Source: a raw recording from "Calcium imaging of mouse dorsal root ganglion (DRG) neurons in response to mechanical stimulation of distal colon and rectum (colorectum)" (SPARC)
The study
The authors remove mouse colorectum with its spinal nerves and dorsal root ganglia (T12 to S1) still attached, keep them in 32–34°C Krebs solution, and image ganglia while the colorectum is stimulated by distension, mucosal shear and then chemicals. The aim is to characterise the chemosensitivity of colorectal sensory neurons and map where they lie.

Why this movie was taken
It is one of many recordings, not chosen for what it shows. It films the L2 ganglion of one male mouse (22.8 weeks, zymosan group; the record does not explain the group). VGLUT2 sensory neurons express GCaMP6f, brighter when calcium rises. The stimulus, read from the file name, is probably graded colorectal distension (15 to 60 mmHg); onset times are not recorded. Only a small share of the neurons serve the colon. Top: widefield fluorescence, reduced in size. Bottom: the same field, aligned, showing each spot's rise over baseline relative to its surroundings (black none, white 4%), lightly smoothed; it hides field-wide changes, and movement, focus shifts, debris or dust can light it up. 175 frames, 0 to 34.8 s, one kept in 12, so brief events can be missed. Scale not recorded.

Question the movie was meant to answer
Do any neurons in this ganglion change their calcium signal during the stimulus, and if so where and when?

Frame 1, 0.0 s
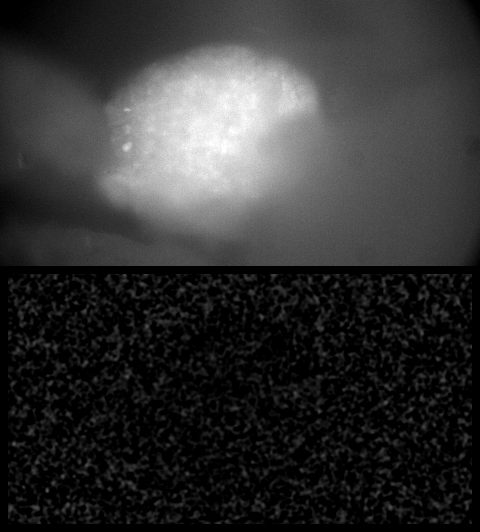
The L2 dorsal root ganglion, a packed cluster of sensory cell bodies, is at rest as filming begins, with no neuron standing out above baseline. Each neuron sends one axon branch to the periphery and another to the spinal cord. In colonic afferents, wall stretch is known to open mechanically gated channels in the endings. The resulting spikes travel to the ganglion and can invade the soma, where voltage-gated calcium channels open and GCaMP6f brightens within a fraction of a second, then fades more slowly. Distension therefore tests which somata receive spikes from the gut. In mice, colonic afferents in the lumbar splanchnic nerves arise mainly from ganglia around the thoracolumbar junction, with a separate pelvic group at L6–S1, so L2 probably holds few responders and silence would be plausible.

The ganglion glows throughout, its fine mottling consistent with crowded somata expressing GCaMP6f, blurred by light from deeper cells. A few small spots near one end are already bright; they could be neurons with high resting calcium or strong expression, or autofluorescent material, and brightness alone does not show firing. The change map holds only fine grain inside and outside the ganglion, weakest over the bright tissue, as expected of camera noise rather than calcium signals.

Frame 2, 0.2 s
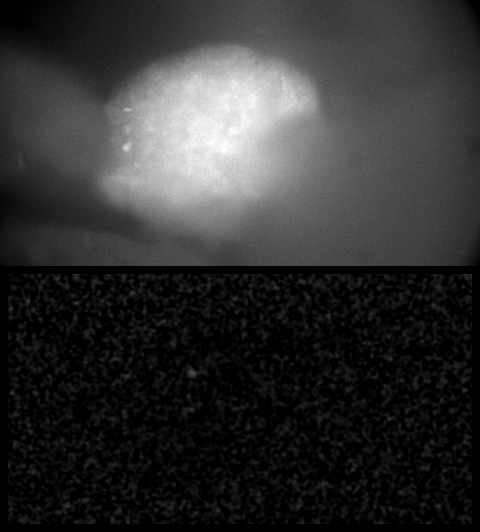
One neuron near the middle of the ganglion may be starting to raise its calcium. A compact patch there has climbed roughly 1% above its surroundings within 0.2 s, where the previous frame had only grain. It stands out because noise is weakest over this bright tissue, and GCaMP6f can brighten this fast when a few spikes invade a soma and open its calcium channels. The signal is diluted by glow from neighbouring and deeper cells, so the cell's own rise could be larger than it looks.

This is still a candidate: the raw image shows no obvious change at that place, and a single frame cannot exclude a chance fluctuation or slight tissue movement. A true transient should persist and then decay. Even if real, it could be spontaneous firing, since the onset of distension is unknown. A fainter patch that barely exceeds the grain overlies one of the already bright spots at the ganglion's end; the others show no clear rise.

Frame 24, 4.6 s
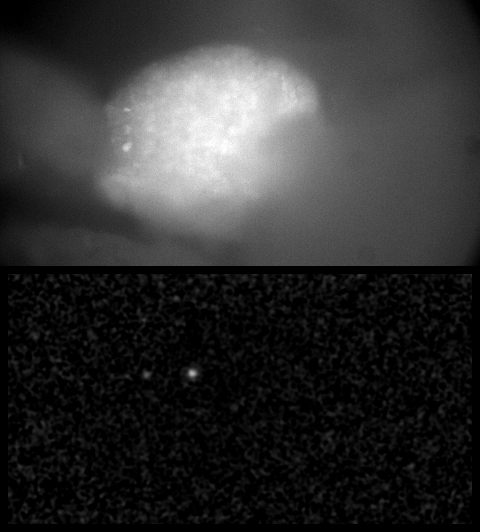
The neuron near the middle of the ganglion is now convincingly active, and it seems to fire in bouts. Its calcium signal reached nearly 2% by 1.6 s, sank toward the noise by 2.4–3.2 s, then climbed to about 3% by 4.2 s and is only slightly weaker now. The return to the same compact spot supports the earlier candidate. GCaMP6f clears within a second or two after a short burst, so the dip probably marks a pause in spiking and the larger second rise more or faster spikes.

A second neuron, between it and the bright spots at the ganglion's end, emerges faintly at 3.8 s and is clearer at 4.6 s. A third site, off the line joining these two cells, flickers to slightly above 1% at 4.0–4.4 s and fades; it is a candidate for a very short burst. Cells rising close together could share a drive such as distension, but chance spontaneous firing remains possible. Tissue movement is unlikely, because the ganglion is still and the brightest fixed spots do not light up alongside them. The faint patch over one of those spots has stayed nearly level since the start, so it is not a spike-driven transient.

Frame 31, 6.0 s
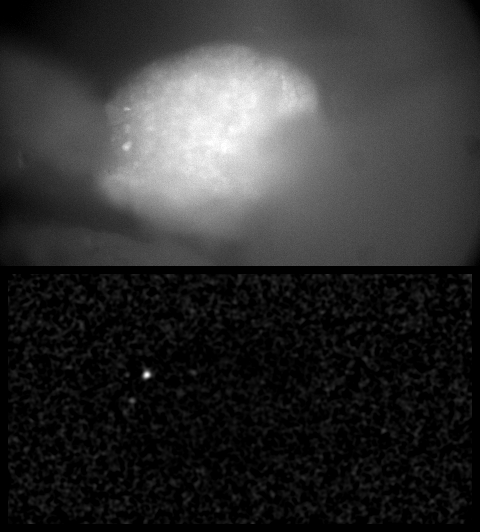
The two neurons have now swapped: the middle one has probably stopped or sharply slowed its firing, while the second has started a strong bout. The middle neuron's calcium signal falls steadily from about 3% to almost the noise in 1.4 s, as expected when calcium is cleared and GCaMP6f releases it. The second neuron holds at slightly above 1% until 5.2 s, then climbs steeply to almost the 4% ceiling of the map by 5.8–6.0 s. That step suggests a switch from sparse spikes to a faster burst.

Their opposite timing weakens the idea of a simple shared drive. Distension could still recruit both if their thresholds or adaptation differ, but independent spontaneous firing fits too. The ganglion itself begins to shift slightly between 5.6 and 6.0 s, as it might if the gut pulled on its nerves, but the second neuron was already active two seconds earlier and its steep rise began before the shift.

A third spot appears at 5.8 s and persists, closer to the fixed bright spots. It may be another neuron, but it arrives with the shift, so residual movement is possible.

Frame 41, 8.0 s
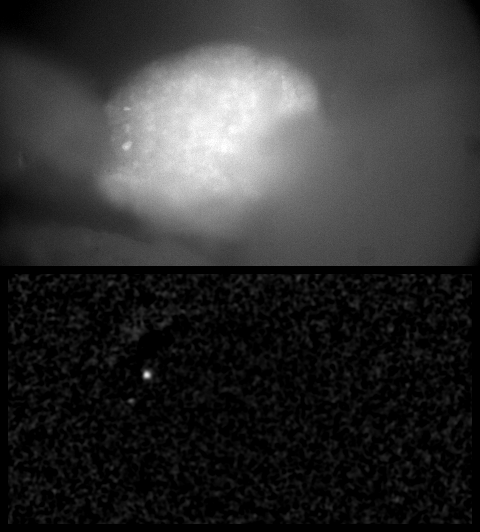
The second neuron has stopped one burst and fired another, so it too works in bouts. Its calcium signal drops from nearly 4% to about 1.5% by 6.6 s, then stays there for almost a second, perhaps sustained by sparse spikes. It climbs from about 2% to near 4% between 7.6 and 8.0 s. This resembles its earlier low signal followed by a steep rise. Repeated bursts could come from an unstable resting membrane or from unsteady input from the gut; without the pressure record, they cannot be separated.

The third spot fades from 6.4 s and is dark by 7.0 s, then returns at 7.4–8.0 s while the shifted ganglion stays where it is, so it is more probably a neuron than a movement artefact. The middle neuron shows no new burst. The off-line site that flickered at 4.0–4.4 s flashes again at 6.8–7.0 s, reaches about 1.4% and is gone by 7.4 s. Its return to the same place suggests a fourth neuron firing very short bursts.

The broad light and dark areas near the ganglion's edge at 8.0 s are too diffuse for single somata and are probably drifting material or movement.

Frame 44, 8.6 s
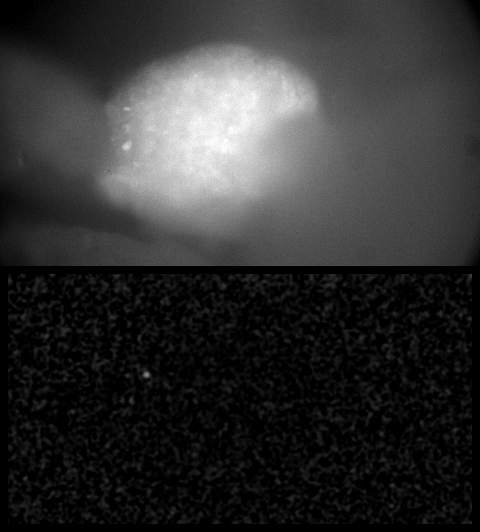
The second neuron has probably stopped its burst or slowed sharply, and its soma is now clearing calcium. Its signal stays near the 4% ceiling through 8.2 s, then falls to roughly 2% by 8.6 s. It dropped at a similar pace after the burst at 6.0 s, so both declines probably reflect calcium clearance and GCaMP6f unbinding after spikes end, rather than slowly waning drive.

The third spot weakens over the same interval, to slightly below 1%, but it peaked at 7.6–7.8 s, about 0.4 s before the second neuron did. It has now twice brightened within half a second of that cell, hinting at shared afferent input or coupling between neighbouring cells. In mouse ganglia, colonic inflammation increases gap-junction coupling among satellite glia and makes neurons more excitable (PMC4602093), but two coincidences could be chance. The middle neuron stays quiet.

The broad light and dark patches slide toward the ganglion's end and vanish by 8.6 s, while the second neuron's signal stays in place. This supports drifting material rather than neural activity.

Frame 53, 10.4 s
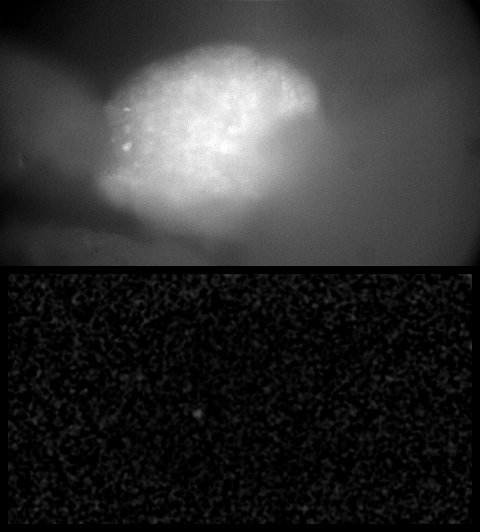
The off-line neuron fires again, almost as soon as the second neuron's calcium signal sinks into the noise. The second neuron finishes clearing calcium between 8.6 and 9.2 s, leaving the ganglion briefly without a clearly active soma. The off-line cell then jumps to about 1.5% by 9.6 s, peaks at 9.8 s and falls back by 10.2 s; it is rising again at 10.4 s. This abrupt rise and decay within a second resemble one spike or a very short burst: in a similar preparation, single spikes gave resolvable GCaMP6f transients that recovered within 1–2 s (PMC6513768).

This is its third appearance at one compact site, after brief flashes near 4 and 7 s, so it is now secure as a separate neuron. The middle neuron has stayed dark since about 6.4 s, and the third spot fades with the second neuron.

The ganglion, displaced since about 6 s, springs back between 10.2 and 10.4 s. A displacement held for about 4.5 s could mark a pressure step pulling on the nerves; published steps lasted 5 s (PMC6513768). The neurons do not follow it together: the second was active before it began and fell silent before it ended. Spontaneous firing remains at least as likely as distension.

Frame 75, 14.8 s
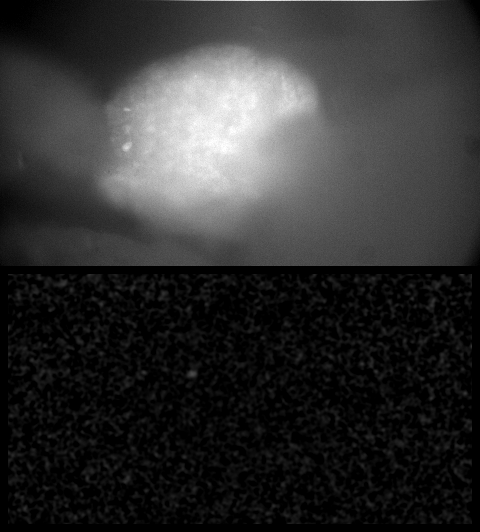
The off-line neuron extends its activity into a bout of about 4.5 s, firing in repeated bursts rather than steadily. Its calcium climbs to near the map's ceiling by 10.8–11.2 s, falls to about 1% by 12.2–12.4 s, jumps back to about 2% at 12.6 s and reaches 3% at 13.2–13.4 s. It then falls to about 1% by 14.0 s and into the noise by 14.8 s. Each jump takes only a few tenths of a second and each decline about a second, so new spikes probably restarted the signal before clearance was complete.

The middle neuron returns weakly after a silence of almost seven seconds. Its site rises to almost 1% at 13.2–13.4 s, eases, then reaches about 1.3% at 14.4 s and is still slightly above 1% at 14.8 s. Its re-emergence while the off-line cell is firing, and its rise while that cell fades, fit two independent bursters rather than one inhibiting the other.

The second neuron shows no clear bout and the third spot stays dark. The off-line cell's largest burst came while the ganglion was back in its undisplaced position, which argues against a simple pressure response if displacement marks the pressure steps.

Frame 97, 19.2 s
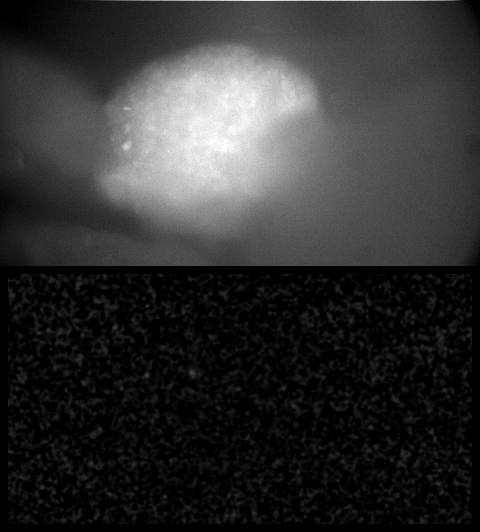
The middle neuron fires another bout, after the off-line neuron gives one more brief flash. The middle cell's weak signal at 14.8 s sinks almost into the noise by 15.4 s and is lost by 17.2 s, then returns at the same compact site at about 1% by 17.8 s. It reaches about 2% by 18.4 s and drops to about 1% by 19.2 s. A short spike burst opening somatic calcium channels, followed by clearance, would fit; the smaller first step probably reflects a few earlier spikes.

Between these signals the off-line neuron jumps to about 1.7% at 16.4–16.6 s and fades by 17.0 s, again like one spike or a very short burst. A fainter speck at the second neuron's site, at most 0.8% at 19.2 s, may be weak activity there. The third spot stays dark.

The ganglion shifts again between 18.6 and 18.8 s and stays displaced, as it did near 6 s, so a second pull from the gut is plausible. The middle neuron began its rise a second earlier and declines once the tissue has moved, so this bout was not started by that pull. Spontaneous firing fits better than recruitment by pressure.

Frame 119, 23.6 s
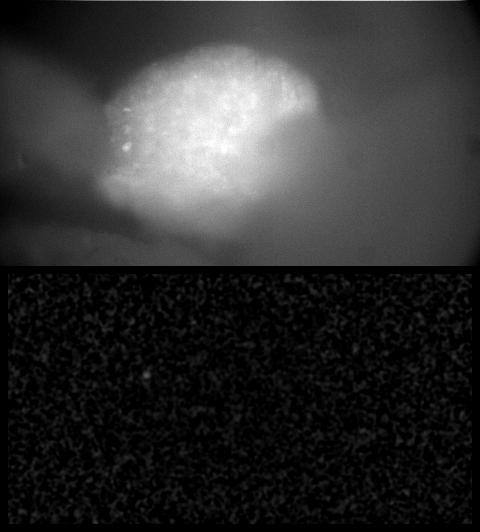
The middle neuron fires a second short bout, then goes quiet, and the second neuron becomes active after a long silence. The middle cell's calcium falls to about 0.4% by 20.2 s, rebounds at the same site to almost 2% by 20.6–20.8 s, weakens to about 1% at 21.4 s and is lost in the noise by 22.6 s. A fast rise and slower fade fit a brief burst of spikes, so this cell, like the others, fires intermittently.

No soma stands out at 22.8 s. At 23.6 s a compact spot reaches about 1.2% at the second neuron's site, the same place as the weak speck at 19.2 s. That cell had shown no clear bout since about 9 s. The fixed bright spots do not light up with it, which argues against movement.

The ganglion, displaced since 18.8 s, slips back at about 23.4 s, another hold of about 4.6 s. The second neuron's rise therefore begins around the release rather than the onset of displacement. Gut afferents can fire on release of stretch, but one coincidence does not show that. Activity still passes between single cells without joint recruitment, so a distension response remains unproven.

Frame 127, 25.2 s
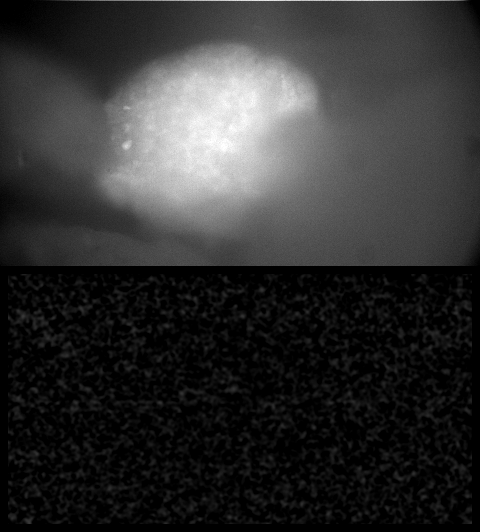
The second neuron fires a short bout in two parts, and it is now quiet. Its calcium signal peaks at almost 2% at 23.8–24.0 s, falls to about 1% at 24.4 s and rises again to about 1.5% at 24.6–24.8 s. It then weakens to about 1% at 25.0 s and is lost in the noise by 25.2 s. The rebound means that a few further spikes arrived before clearance from the first group was complete.

No other soma joins it. The third spot, which brightened beside this cell near 6 and 8 s, stays dark, so their pairing is not obligatory.

The ganglion shifts abruptly at 25.0–25.2 s, farther than before, and faint streaks cross the map, so movement could hide the last trace of the transient. Similar shifts began near 6 and 18.8 s and were held for about 4.5 s, which suggests repeated pulls from the gut, probably distension steps, rather than random bath flow. This neuron's bout ran its course while the tissue was back at rest, so it was not driven by the onset of this pull, and no recruitment accompanies it yet.

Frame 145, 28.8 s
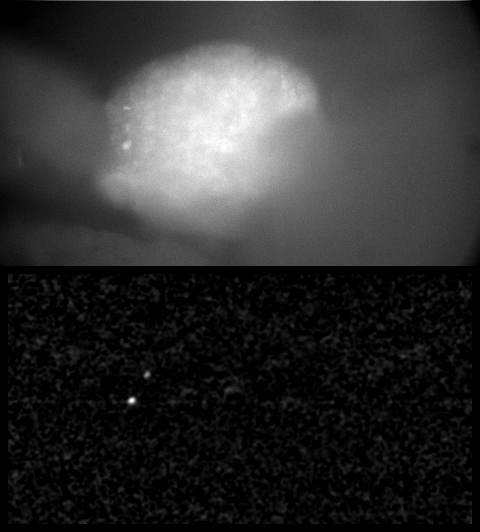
The third spot and the second neuron start overlapping bouts, and the third spot is now secure as a neuron. It is near the noise at 26.4 s, reaches almost 3% by 27.0 s and nears the map's ceiling at 27.6 s. It dips at 28.0–28.2 s and rebounds by 28.4–28.8 s, so a second volley of spikes probably invaded its soma before calcium cleared. The second neuron follows about half a second later, peaks above 3% at 28.4 s and fades to about 2% by 28.8 s, while the third stays high.

These are the same two cells that brightened together near 6 and 8 s, so this is a third overlap. Their staggered onsets and opposite changes argue against tight coupling, though a common gut input could recruit both at different thresholds.

Faint arcs in mid-ganglion persist from 25.4 s while the ganglion stays displaced; they are probably specks on the optics revealed by the tissue's shift. The compact spots fluctuate while the displacement changes little, so movement does not explain them. If the displacement is the gut pulling during distension, this is the largest pull so far and these cells are candidate responders. The third neuron, however, starts about 1.4 s after the pull, and spontaneous bursting fits too.

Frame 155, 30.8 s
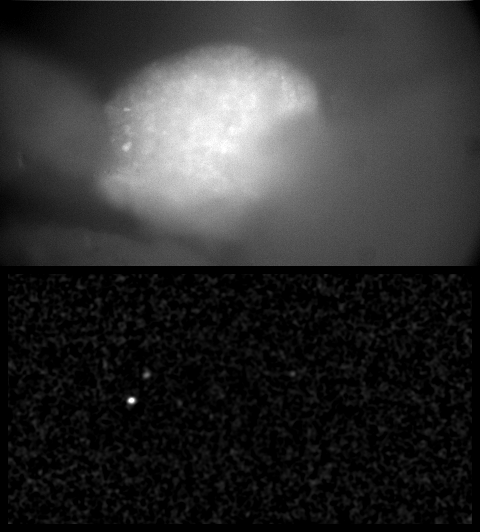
The third neuron moves from separate volleys to sustained firing, while the second continues at a lower level. The third soma stays at or near the map's ceiling from 29.0 to 30.8 s. The ceiling hides its rhythm, but its own brightness against nearby tissue climbs to about 10–12% in sharp steps near 29.4 and 30.2 s, each partly decaying before the next. That sawtooth suggests that repeated single spikes or short bursts, somewhat under a second apart, replace calcium before it is cleared. The second neuron weakens to about 1.3% by 29.6–29.8 s and recovers slightly by 30.8 s, consistent with sparse spikes.

The ganglion springs back between 29.8 and 30.0 s, ending a displacement of almost 5 s, and the mid-ganglion arcs fade with it. The third neuron's signal does not drop with them, further evidence against a movement artefact. If the displacement marks a distension step, this cell started late in it and is outlasting it, as an after-discharge or an independent spontaneous bout could.

A faint speck toward the ganglion's opposite end emerges from about 30.0 s and reaches about 1% by 30.8 s; it is just a candidate.

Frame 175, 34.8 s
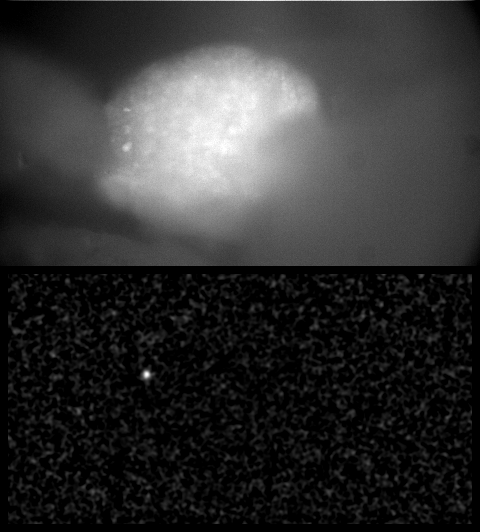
The third neuron ends its long bout, and the second starts a new one as filming stops. The third soma dips slightly at 31.8–32.0 s, rebounds after one more volley at 32.2 s, then falls to about 1.7% by 33.4 s and almost into the noise by 34.2 s. This decline suggests that spiking stopped or slowed sharply and calcium clearance took over. At almost 7 s, this is the longest bout here, and it outlasts the ganglion's return at 30.0 s by more than 2 s. The second neuron is lost in the noise by 31.4 s, begins to rise at about 34.2 s and nears the ceiling by 34.8 s, too steep a climb for sparse spikes. Noise is higher in this last frame, but the rise far exceeds it.

The middle neuron also returns briefly: its site rises slightly at 31.6–31.8 s and reaches about 1.3% at 32.8 s before fading, again without the others. The speck toward the opposite end fades by about 31.6 s and does not return.

To the end, a few neurons fire intermittently in separate or overlapping bouts, now without any displacement of the ganglion. Their calcium changes are convincing, but without pressure timing or broader recruitment, spontaneous firing cannot be separated from a distension response.

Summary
The L2 ganglion packs together sensory somata that spikes arriving along their axons can invade, opening calcium channels and brightening GCaMP6f. At 0.0 s no soma stands out. Four neurons then raise calcium in separate or overlapping bouts, each returning to its own fixed site. The middle neuron is active at 0.2–2.2 and 3.4–6 s, then more weakly at 13–15, 17.8–22 and 32.6–33.2 s. The second neuron is active at 3.6–9, 23.6–25 and 27.2–31 s and again from 34.2 s. The third, nearest the fixed bright spots, fires weakly around 6 and 8 s and strongly from 26.6 to about 33 s. The off-line neuron flashes at 4.0–4.4 and 6.8–7.0 s, fires a bout at 9.4–14 s, flashes at 16.4–16.8 s and then stays silent. Signals fall within about a second once spiking probably stops. Activity never spreads across the ganglion.

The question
Partly answered. Four neurons clearly change their calcium signal, and the movie shows where and when. The strongest moments are 4.2 s for the middle neuron, 6.0, 8.2, 28.4 and 34.8 s for the second, 29–32.4 s for the third, and 11.2 and 13.4 s for the off-line one. Signals stay compact, recur at fixed sites and vary independently of tissue shifts, so movement is an unlikely cause. The movie does not show that distension caused them. Pressure times are missing, but the ganglion is displaced at about 5.8–10.2, 18.8–23.2 and 25.2–29.8 s, with a barely detectable shift at 12.4–16.8 s. A second distension recording of this ganglion shows four displacements at the same times, and published steps lasted 5 s (PMC6513768), so these probably mark the four steps. None of the four neurons follows them: two are active before the first, the off-line cell fires most strongly between two and is silent in the last two, and the middle neuron fires across them. The third is the best candidate for a response to the largest displacement, but it starts about 1.4 s late and outlasts it by over 2 s. Quiet cells may still have responded weakly, briefly or below focus.

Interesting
1. Neurons fire in irregular bouts, several with long silences. Three of the four sites also fire in another distension recording, and two in a shear recording, in both cases starting before the first tissue displacement. Ongoing discharge from cut axons or zymosan-sensitised endings is likely, though gut-driven input is not excluded. I am confident of the bouts, not the cause. Record without distension, in control mice, and before and after blocking conduction between gut and ganglion; in inflamed paws, lidocaine on the nerve silenced such firing (PMC11017743).

2. The second and third neurons overlap around 6, 8 and 27–31 s, but the second is active alone at 24 and 34.8 s, and neither leads consistently. They may share input or have weak, variable coupling through satellite glia. Confidence is low, because chance is possible. Cross-correlate the full-rate recording, then test gap-junction blockers.

3. The four active somata lie in the half of the ganglion toward the fixed bright spots. This could reflect neurons serving one target, or better focus there, but another recording of this ganglion shows an active site in the other half, so the clustering may be chance. Retrogradely label colonic neurons and image several focal planes.

